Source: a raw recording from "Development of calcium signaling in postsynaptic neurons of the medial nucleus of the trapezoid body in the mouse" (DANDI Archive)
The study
The medial nucleus of the trapezoid body (MNTB) is an auditory brainstem relay of glycinergic neurons, each driven by a giant glutamatergic synapse, the calyx of Held. The authors image calcium in slices from mice aged one day to three weeks, spanning hearing onset (about day 12), while giving receptor agonists or trains of electrical stimuli.

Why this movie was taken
It is one of many recordings across ages and drugs; here NMDA, agonist of NMDA-type glutamate receptors, is applied to a slice from a female mouse at postnatal day 14. Widefield GCaMP fluorescence brightens as calcium rises. Left: fluorescence at fixed contrast, uncorrected for bleaching. Right: dF/F against each pixel's first 40 s, roughly corrected for bleaching, from -8.4% (black) to +25.1% (white); dark grey is no change. The 199 frames, about 3 s apart, cover 0 to 594.9 s. Pixels are binned 3x3; motion is uncorrected. Paired light and dark edges suggest movement, slow darkening may be bleaching, and bands or uniform shifts may be optical. Drug times, dose and scale are not recorded. The recording was not selected for its content and may be uneventful.

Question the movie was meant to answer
Does fluorescence in the MNTB change during a run with NMDA at this age, and if so when, where and in which direction?

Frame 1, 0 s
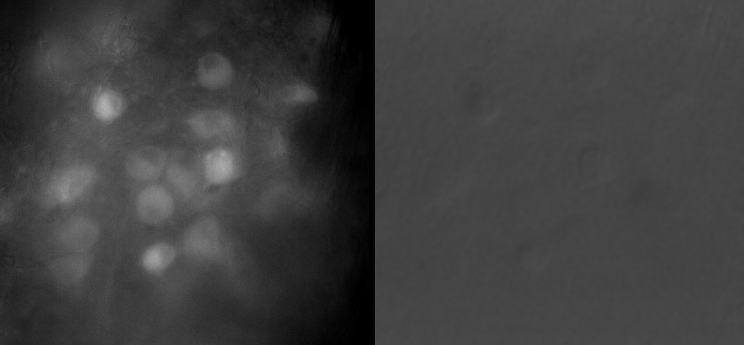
The MNTB principal neurons in this slice are at rest, about two days after hearing onset. Around fifteen rounded, GCaMP-filled cell bodies stand out from a hazy background of out-of-focus cells and neuropil. In the intact brainstem, each would be driven by one calyx of Held, whose glutamate opens fast AMPA receptors and slower NMDA receptors, and the neuron would then release glycine onto auditory targets.

The experiment bypasses the calyx by supplying NMDA directly. Opened NMDA receptors admit calcium, but at resting voltage magnesium plugs much of the pore, so the response depends on receptor number, subunits and depolarization, which can also recruit voltage-gated calcium channels. Published recordings show that NMDA currents persist in the mature MNTB but become faster as GluN2C comes to dominate (PMC4929335), so a P14 neuron should still be able to respond.

The somata differ several-fold in GCaMP brightness. That probably reflects expression and focal depth as well as resting calcium. The brightest, evenly filled cells could be calcium-loaded, since GCaMP-filled neurons in neonatal cortical slices go with injury (PMC11232372), but one frame cannot settle this. The dF/F map is almost flat, with only faint edges at a few cells, so no neuron is clearly departing from its baseline; this frame belongs to that 40 s reference.

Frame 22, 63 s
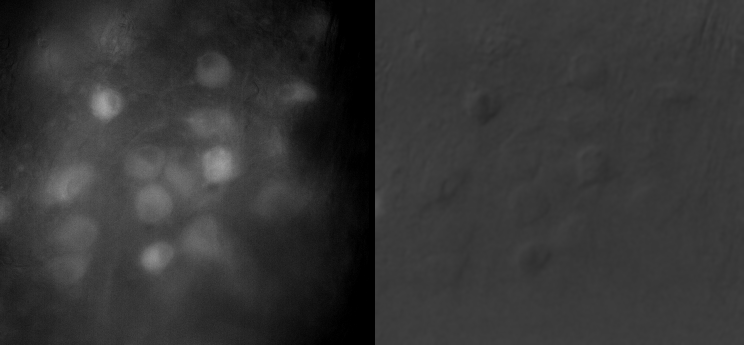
The MNTB neurons show no shared calcium rise in the first minute, but three of them probably fire isolated calcium transients of their own. One out-of-focus neuron beside the darker tissue brightens by about 1% within a single frame near 30 s, holds for some 15 s and fades by about 60 s. A blurred patch around the bright soma near the upper corner follows from about 33 to 45 s; it is wider than that soma, so a deeper neuron may be the source. A third neuron, cut off at the field edge, rises from about 42 s and is still elevated at 63 s.

The abrupt onset and slower fade fit calcium entry during a burst or depolarization, followed by extrusion, better than the steady drift of the slice. Their different start times argue against a bath-wide agonist effect, so NMDA has either not arrived or is not yet opening enough receptors to load most cells. What triggers them cannot be told here: residual synaptic input, intrinsic excitability or injury are all possible.

Most somata keep their brightness. The paired light and dark rims that sharpen on the brightest cells fit a slow sideways drift, and the slight overall darkening fits residual bleaching, not a calcium fall.

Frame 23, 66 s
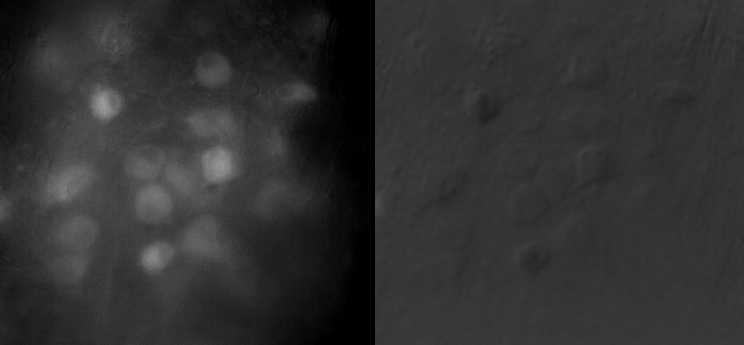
The MNTB neurons still show no calcium response to NMDA. Over these 3 s the whole field dims together by roughly one percent, with somata, neuropil and nearly cell-free tissue falling alike. Neurons differing in receptor number, expression and depth would not be expected to lower their calcium by the same small amount at once, so a shift in illumination or focus is more likely than calcium extrusion. It is also too abrupt for bleaching alone.

Against this lower background, the outlines of several in-focus somata stand out slightly more. That fits the continuing slow drift of the slice; the cell interiors have not clearly brightened, so I would not call it a response. The neuron cut off at the field edge stays brighter than its surroundings, so its elevation has now lasted over 20 s. That is longer than a brief spike-driven transient would usually last and suggests prolonged firing or depolarization. The tissue is drifting slowly toward that edge, which would carry the cell out of view, not into it.

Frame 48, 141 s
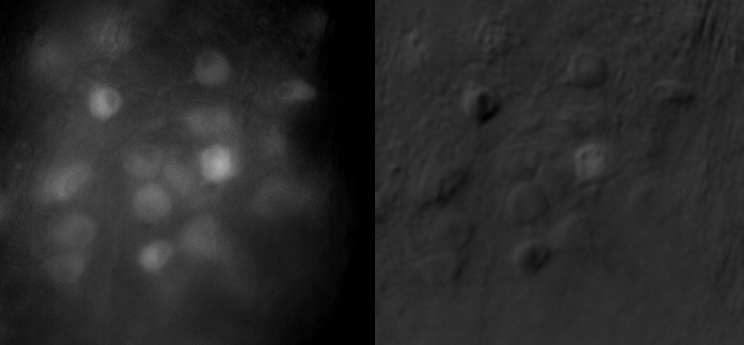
One MNTB principal neuron, the brightest soma near the centre of the group, is now probably accumulating calcium. Until about 117 s it showed mainly displaced rims, but by 129 s its interior has begun to brighten, and at 141 s the whole cell body stands about 4% above its surroundings. Drift alone would give paired light and dark edges, as in the other bright somata, which still lack a net rise, and the drift has not quickened.

A gradual climb over some 20 s fits sustained entry, perhaps through NMDA receptors as agonist arrives, with this cell leading because it has more receptors or is already depolarized enough to relieve magnesium block. A spontaneous rise remains possible, since other single neurons brightened on their own in the first minute, and one neuron does not make a population response.

The neuron at the field edge fades back to its surroundings over about 85 to 105 s. It rose and then fell while the tissue moved slowly in one direction, so a long calcium transient explains it better than displacement, although its position at the edge limits confidence. The mild general darkening again looks optical.

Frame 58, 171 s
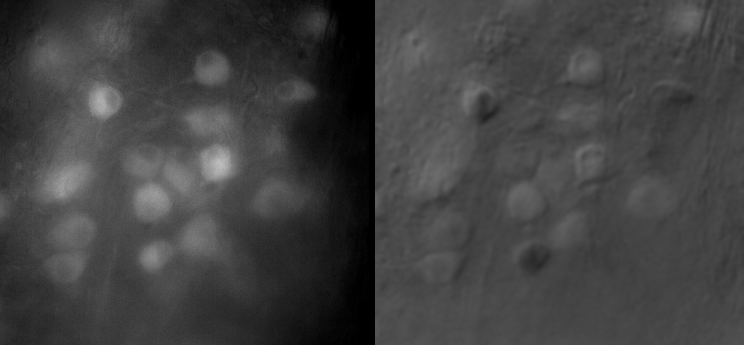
The MNTB principal neurons are now beginning a shared calcium rise, the first sign of a population response. From about 156 s the tissue brightens slowly. By 162 to 165 s out-of-focus cells at the darker flank and its upper corner start to emerge, and by 171 s the large round soma below the centre, the uppermost soma and several others have filled in evenly, a few percent above their surroundings. Whole-cell filling without paired edges favours calcium entry over drift.

Near-synchronous onset in scattered cells fits NMDA reaching the slice and opening receptors, with depolarization probably relieving magnesium block and perhaps recruiting calcium channels. The diffuse rise around the elongated neuron opposite that flank may come from deeper cells and neuropil, but the gain in nearly cell-free tissue could be scattered light or an optical shift.

The small bright soma lowest in the central group remains below baseline, so responses are uneven. The neuron that brightened earlier has not climbed with the others, so its early rise was probably separate, or partly focus.

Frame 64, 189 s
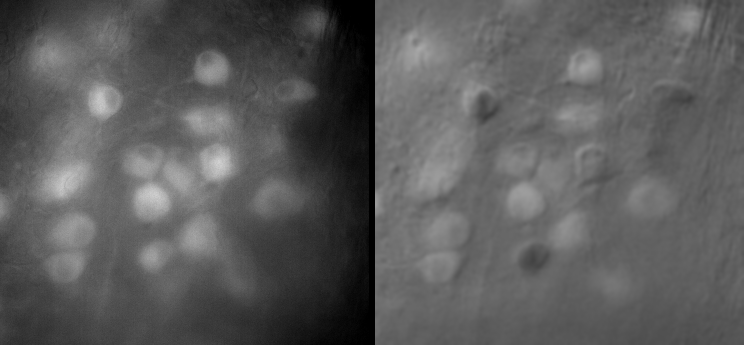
The MNTB calcium rise is strengthening and recruiting more neurons, so the population response first suspected at 171 s is now convincing. The large round soma below the centre and the uppermost soma climb smoothly to roughly ten percent above baseline, and the paired somata at the flank opposite the darker tissue follow. A deep neuron below and beyond the central group, invisible in the dF/F map at 171 s, emerges from about 183 to 186 s. Its delay could reflect slower NMDA penetration or a weaker initial response.

The gradual climb without recovery fits entry through NMDA receptors outpacing extrusion and buffering, probably amplified as depolarization relieves magnesium block. Neuropil and deep cells may add to the rising haze, but its spread into cell-sparse tissue suggests scattered light or an optical shift too.

The brightest central soma, which rose first, is about 6% above baseline but stands out from its surroundings less than at 150 s, so its early load is being cleared or masked while its neighbours fill. The small bright soma has come back to about its starting level and lags the tissue around it. High resting calcium could leave both cells' GCaMP little range, though drift and focus may also mask responses.

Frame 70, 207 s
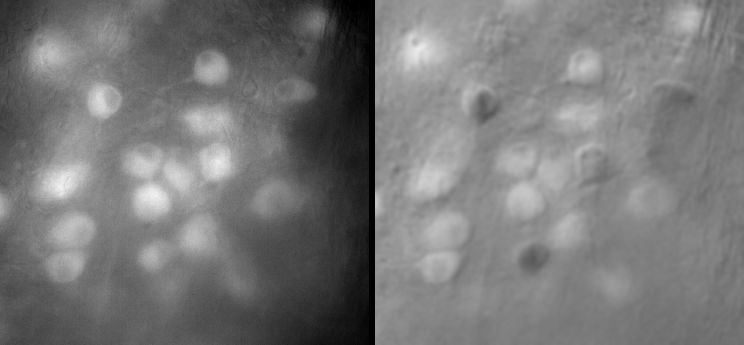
The MNTB response is now diverging between neurons: those recruited late keep accumulating calcium relative to their surroundings, while several early responders level off. The out-of-focus cell in the upper corner opposite the darker flank climbs most, approaching the top of the dF/F range by 207 s. The paired somata below it also climb, but so do central cells that started late, including the soma beside the large round one and the narrow soma wedged among them, so the pattern does not belong to one flank. There calcium entry probably still exceeds extrusion and buffering. Later NMDA arrival, greater depth or more NMDA receptors could each explain their longer climb.

The large round soma, the uppermost soma and the blurred neuron beside the darker tissue gain little beyond the rising background. Calcium pumps, sodium-calcium exchange and mitochondrial uptake may be catching up with entry, possibly helped by calcium-dependent inactivation of NMDA receptors, though none of these is measured here.

The field-wide rise is not steady, dipping at 201 s in cells and cell-sparse tissue alike, so part of it is probably optical. The small bright soma is now about 4% above its baseline but below the surrounding rise, so it shows no response of its own.

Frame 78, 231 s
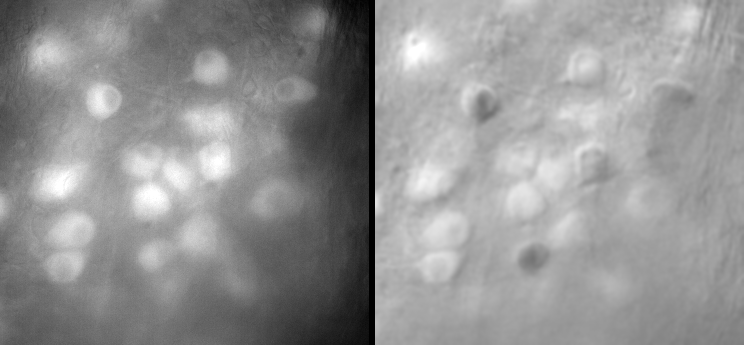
The MNTB calcium response is reaching its crest in most cell bodies while the diffuse signal between them keeps rising. The narrow soma wedged among the central cells, the soma beside the large round one and the paired flank somata gain on their surroundings until about 216 to 219 s and then only keep pace, which suggests that calcium clearance there has caught up with entry. The large round soma, the uppermost soma and the blurred neuron beside the darker tissue were at their clearest near 207 s and now lose contrast. Only the upper-corner cell still climbs clearly relative to its surroundings. It reaches the map's ceiling, so its further course may be hidden.

The background climbs from about 10% at 207 s to 14% at 231 s, including in cell-sparse tissue. NMDA-driven calcium in dendrites and deeper cells, spread by scattering, probably contributes, because the rise is smaller away from the cells. An optical shift could still add to it, and either way the haze inflates every soma's apparent response.

The small bright soma rises to about 8% above its own baseline but less than the tissue around it, so most or all of that could be haze, and neither a calcium fall nor a clear response is shown.

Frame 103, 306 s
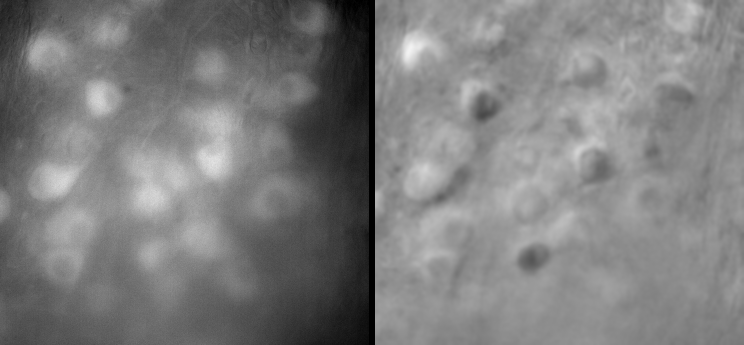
The MNTB calcium response has passed its peak, and most responding neurons are losing their net signal. The diffuse signal stays near its maximum of about 15% until roughly 255 s and then falls to about 11%, but the cell bodies lose contrast against it earlier and further. The large round soma below the centre and the paired flank somata keep only about a quarter or less of their peak contrast, and the narrow central soma nearly merges with the background. This fits extrusion and mitochondrial uptake overtaking entry, because NMDA is washing out or its receptors are desensitizing or inactivating. Recovery is incomplete: the upper-corner cell and the elongated flank neuron stay elevated.

Focus is also changing, so the loss of contrast cannot all be read as calcium clearance. Several somata now show dim centres, probably nuclei with little GCaMP, while others blur and previously faint cells become distinct. The elongated neuron gains a dark edge on one side as its outline shifts. Prolonged NMDA can swell neurons in other preparations, which might displace tissue here, but the sideways drift has kept much the same slow pace since before the response, so simple drift is at least as likely.

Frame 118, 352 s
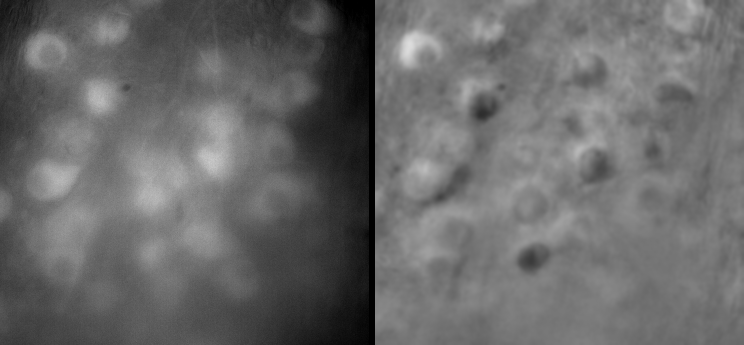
The MNTB neurons continue to recover slowly, with no second calcium rise. From 306 to 352 s, somata and cell-sparse tissue lose signal together, though most of the field is still above baseline. Clearance outpacing a waning NMDA drive fits this decline, but its evenness suggests that falling scattered light, bleaching or an optical shift contributes too.

The upper-corner neuron and the elongated flank neuron remain the most elevated, though both are fading in part. The upper-corner cell now shows a sharper cytoplasmic ring around a dim centre, probably a nucleus with little GCaMP. Its persistent rim could mean slower calcium recovery or simply cytoplasm moving into focus; its darker centre need not be calcium loss.

The dark edges on the elongated neuron and several bright central somata deepen in place. They fit persistent displacement, with some shape change possible, on a falling background. The small soma is now near or slightly below baseline, too small a change to call a calcium fall.

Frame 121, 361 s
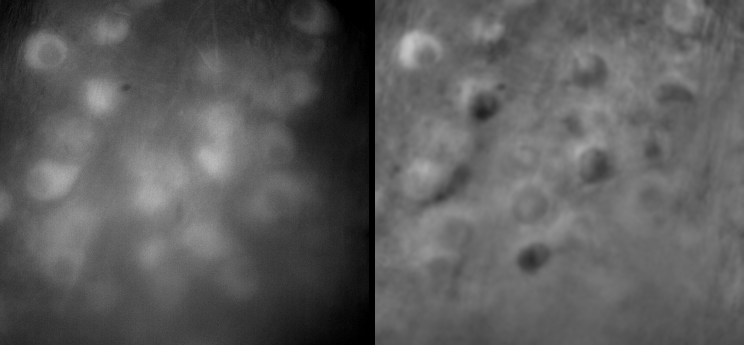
The MNTB neurons show no new calcium event over these 9 s; the population stays in its slow, incomplete recovery. Somata and cell-sparse tissue together dim very slightly by 361 s, about as much as frame-to-frame flicker, so this step alone cannot be read as calcium clearance.

The pattern between cells holds. The upper-corner neuron keeps its raised cytoplasmic rim around a dim centre, and the elongated flank neuron remains partly elevated, with its dark edge unchanged. If these signals are calcium, extrusion and uptake are only slightly ahead of entry, perhaps because some NMDA remains or the cells clear a heavy load slowly. A lasting change in focus or position could equally hold such fixed rims and dark patches in place. The absence of a rebound or spreading rise gives no sign that calcium regulation is failing across the group.

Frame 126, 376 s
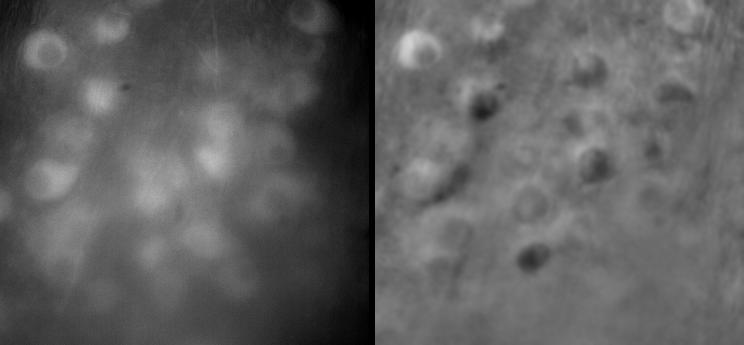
The MNTB neurons continue their slow recovery, with no new calcium rise over these 15 s. Setting aside brief dim frames such as that at 361 s, the field settles from just under 7% to a little over 6% above baseline, in somata and cell-sparse tissue alike. So this is not a plateau, but the step is too small and too evenly shared to measure calcium clearance in any one cell.

The upper-corner neuron keeps its bright cytoplasmic rim, and the elongated flank neuron keeps its modest elevation beside an unchanged dark edge. If these signals are calcium, clearance is only slightly ahead of entry, perhaps because residual NMDA still opens some receptors or mitochondria slowly release stored calcium. However, most of the tissue also remains several percent above baseline, including areas with few cells, so part of this elevation is probably haze or an optical offset. The dark patches on the bright somata hold their shape over this interval, as expected from a displacement too slow to see in 15 s, and they give no sign of rapid swelling.

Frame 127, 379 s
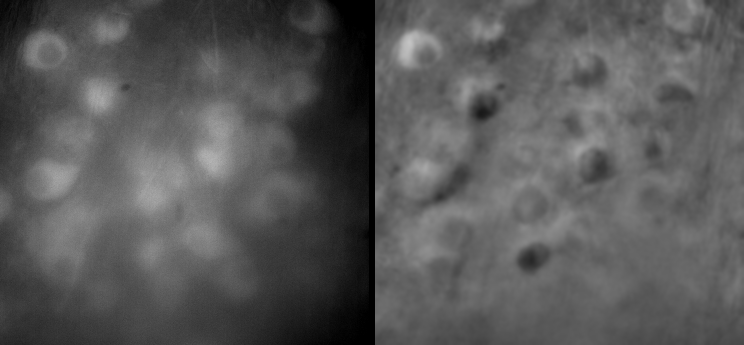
The MNTB neurons show no calcium event over these 3 s, late in a slow recovery. The field dims by about a percent in one step, including the blurred neurons beside the darker tissue and the cell-sparse area beyond them. A shared step this small is within the earlier flicker, so it is not evidence of faster calcium clearance.

The upper-corner neuron keeps its raised cytoplasmic rim, the elongated flank neuron its partial elevation, and the dark patches on the bright somata stay in place. No soma fills in or fades relative to its neighbours, which argues against a new sustained load in any single neuron, although a brief spike-driven transient could fall between frames. The remaining elevation could be slowly cleared calcium or a lasting focus offset, and this interval does not separate them.

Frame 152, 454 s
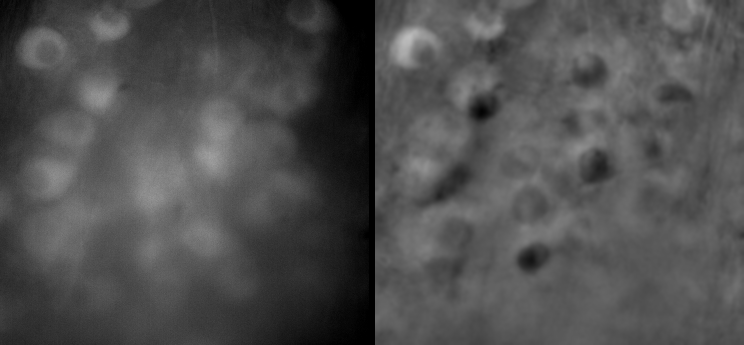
The MNTB neurons continue their slow loss of signal, with no new calcium rise. From about 391 s, somata, neuropil and cell-sparse tissue dim together by a couple of percent, and by 454 s the field is still some 3 to 4% above baseline. Calcium extrusion outpacing any remaining NMDA-driven entry could contribute, but such an even fall fits falling scattered light or imperfect bleaching correction just as well.

The large round soma below the centre is now slightly dimmer than its surroundings, so it shows no distinct calcium load, though it has also blurred. The upper-corner neuron keeps its raised cytoplasmic rim, which has spread slightly outward. Beside it at the field edge, a soma hardly visible at rest now shows a crescent of cytoplasm around a dim centre, while the uppermost soma that responded earlier has nearly dissolved into haze. One cell sharpening as another blurs shows that a different depth of tissue is coming into focus, with slight swelling possible. The dark patches on the bright somata also deepen, as expected if they mark where in-focus cells used to be.

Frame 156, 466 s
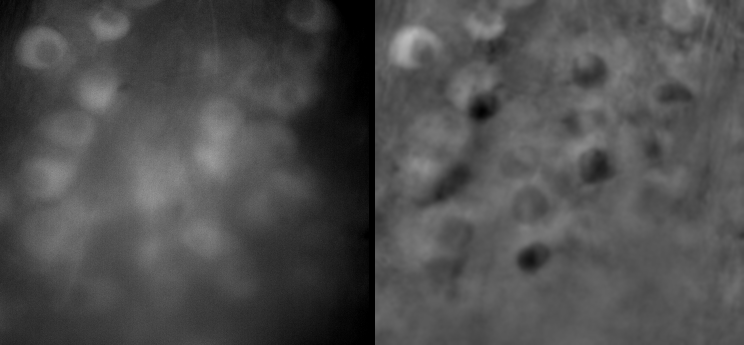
The MNTB neurons show no calcium event over these 12 s. The population stays close to its baseline, late in an incomplete recovery, and the field dims by no more than the usual flicker, in somata and cell-sparse tissue alike. The slow fall seen up to 454 s is therefore too gradual to follow here, and nothing suggests that calcium clearance has sped up or that entry has resumed.

The upper-corner neuron still holds its raised cytoplasmic rim around a dim centre. Below it, the bright flank soma keeps a raised cap beside a deep dark patch, a pairing that fits a cell body displaced from its starting position better than calcium falling below rest. The large round soma below the centre remains slightly dimmer than its surroundings, so it shows no sign of a retained NMDA-evoked load, though focus change could hide a small one.

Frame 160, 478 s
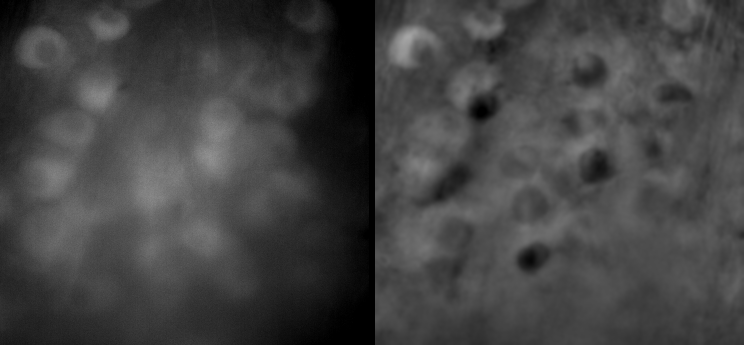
The MNTB neurons stay near baseline, with no calcium event over these 12 s. The field dims by nearly two percent, unevenly from frame to frame and in somata, neuropil and the cell-sparse area beyond the darker flank alike. A fall shared with tissue that holds few cells is more probably flicker or residual bleaching than calcium extrusion, although a slow final clearance could be hidden within it.

The differences between cells are unchanged. The upper-corner neuron keeps its raised cytoplasmic rim, and the dark patches on the bright somata neither spread nor fill in. The rim follows the field's slow decline but stays about 12% above the rest of it. If that reports calcium, the cell is holding an excess nearly four minutes after the population peak, which would need lingering entry or slow release from mitochondria. A lasting shift of its cytoplasm into focus explains such a steady difference more simply.

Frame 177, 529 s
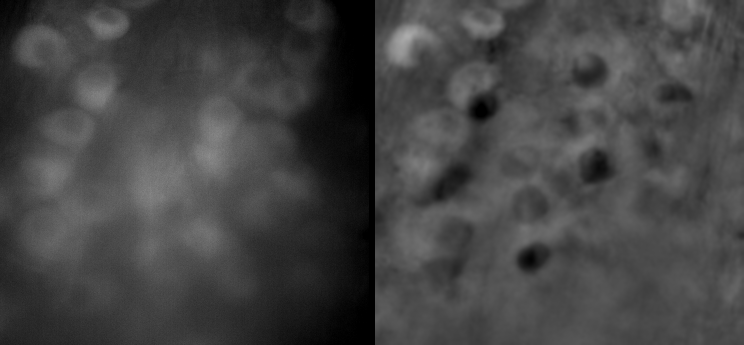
The MNTB neurons stay near baseline, with no new calcium rise over these 51 s. Somata and cell-sparse tissue flicker together by about a percent on top of a very slow shared decline, from nearly 3% to about 2% above baseline. Any remaining NMDA-driven entry must be slightly exceeded by clearance, or too small to see beneath this shared signal.

What continues is mostly slow displacement or refocusing. The soma at the field edge beside the upper-corner neuron and the upper flank somata look crisper as cytoplasmic rings around dim, probably nuclear, centres, while cells in the central group and the uppermost soma that responded earlier remain blurred. The upper-corner neuron's raised rim persists, again fitting a focus change better than a fresh calcium load.

The small soma lowest in the central group now lies clearly below its baseline, beyond the near-baseline state I described at 352 s, and barely stands out in fluorescence. A compact bright cell leaving focus would lose signal this way; faster local bleaching, GCaMP loss or falling resting calcium are possible but not separable here.

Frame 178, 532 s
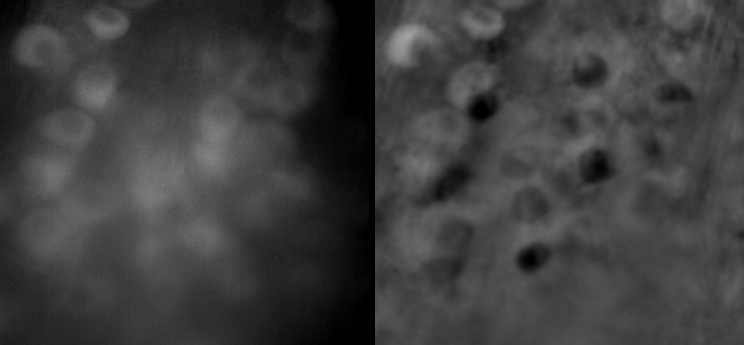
The MNTB neurons show no calcium event over these 3 s. Somata, neuropil and cell-sparse tissue dim together by about a percent or less, which is within the flicker seen since about 350 s. Cells that differ in their earlier NMDA response would not be expected to clear calcium in such equal steps, so this is not evidence of faster extrusion.

The upper-corner neuron keeps its raised cytoplasmic rim, the flank somata below it stay faintly elevated, and the dark patches beside them and on the small lowest soma neither spread nor fill in. That stability means that whatever holds these differences, most simply a lasting change in position or focus, acts far more slowly than one frame interval. A small, slowly cleared calcium load in the raised cells remains possible but cannot be tested over this step.

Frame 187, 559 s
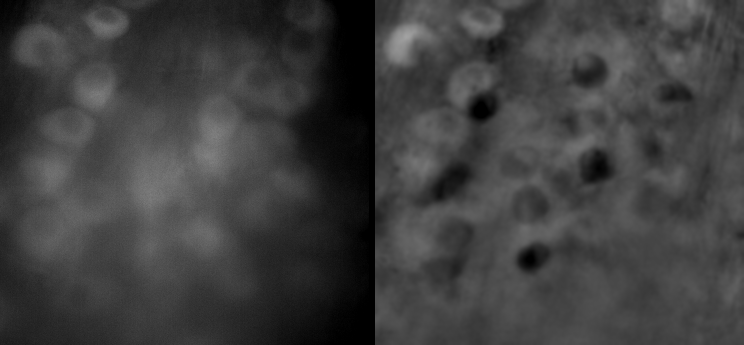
The MNTB neurons stay near baseline, with no calcium event over these 27 s. Somata, neuropil and cell-sparse tissue keep flickering together by about a percent with no clear trend, so any remaining NMDA-driven entry is either matched by clearance or too small to see.

More than five minutes after the population peak, no soma has begun a second climb. In other neurons, excitotoxic NMDA exposure can cause a delayed, sustained calcium rise as mitochondria and extrusion fail; nothing like that appears here, though the recording may be too short to exclude it.

The upper-corner neuron keeps its raised cytoplasmic rim, and the large round soma below the centre stays slightly dimmer than its surroundings. The small lowest soma and the dark patch below the bright flank soma hold their shape, but their cores lie near the bottom of the dF/F range, so a further loss there could go unseen.

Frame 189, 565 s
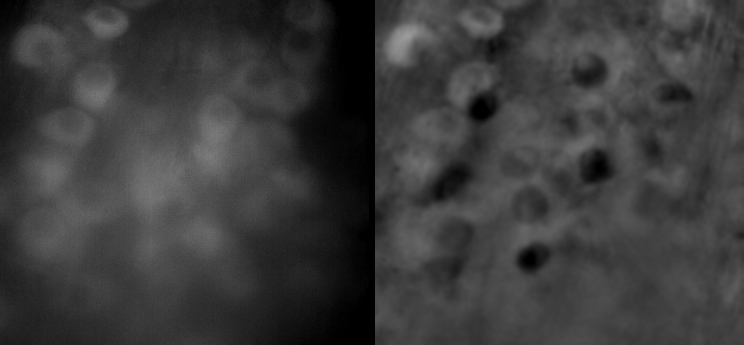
The MNTB neurons show no calcium event over these 6 s. Somata, neuropil and cell-sparse tissue dim slightly together at 562 s and largely recover by 565 s. A dip shared by cells that responded so differently to NMDA, and reversed within one frame, is flicker in light or focus rather than a pulse of calcium clearance and re-entry. The blurred neurons bordering the darker flank follow the same dip, so they give no sign of a local response.

The upper-corner neuron keeps its raised cytoplasmic rim, and the dark patches on the flank and central somata keep their outlines. Nothing here separates a slowly cleared calcium load from a lasting shift in position or focus, but the population is neither reloading with calcium nor measurably recovering further on this timescale.

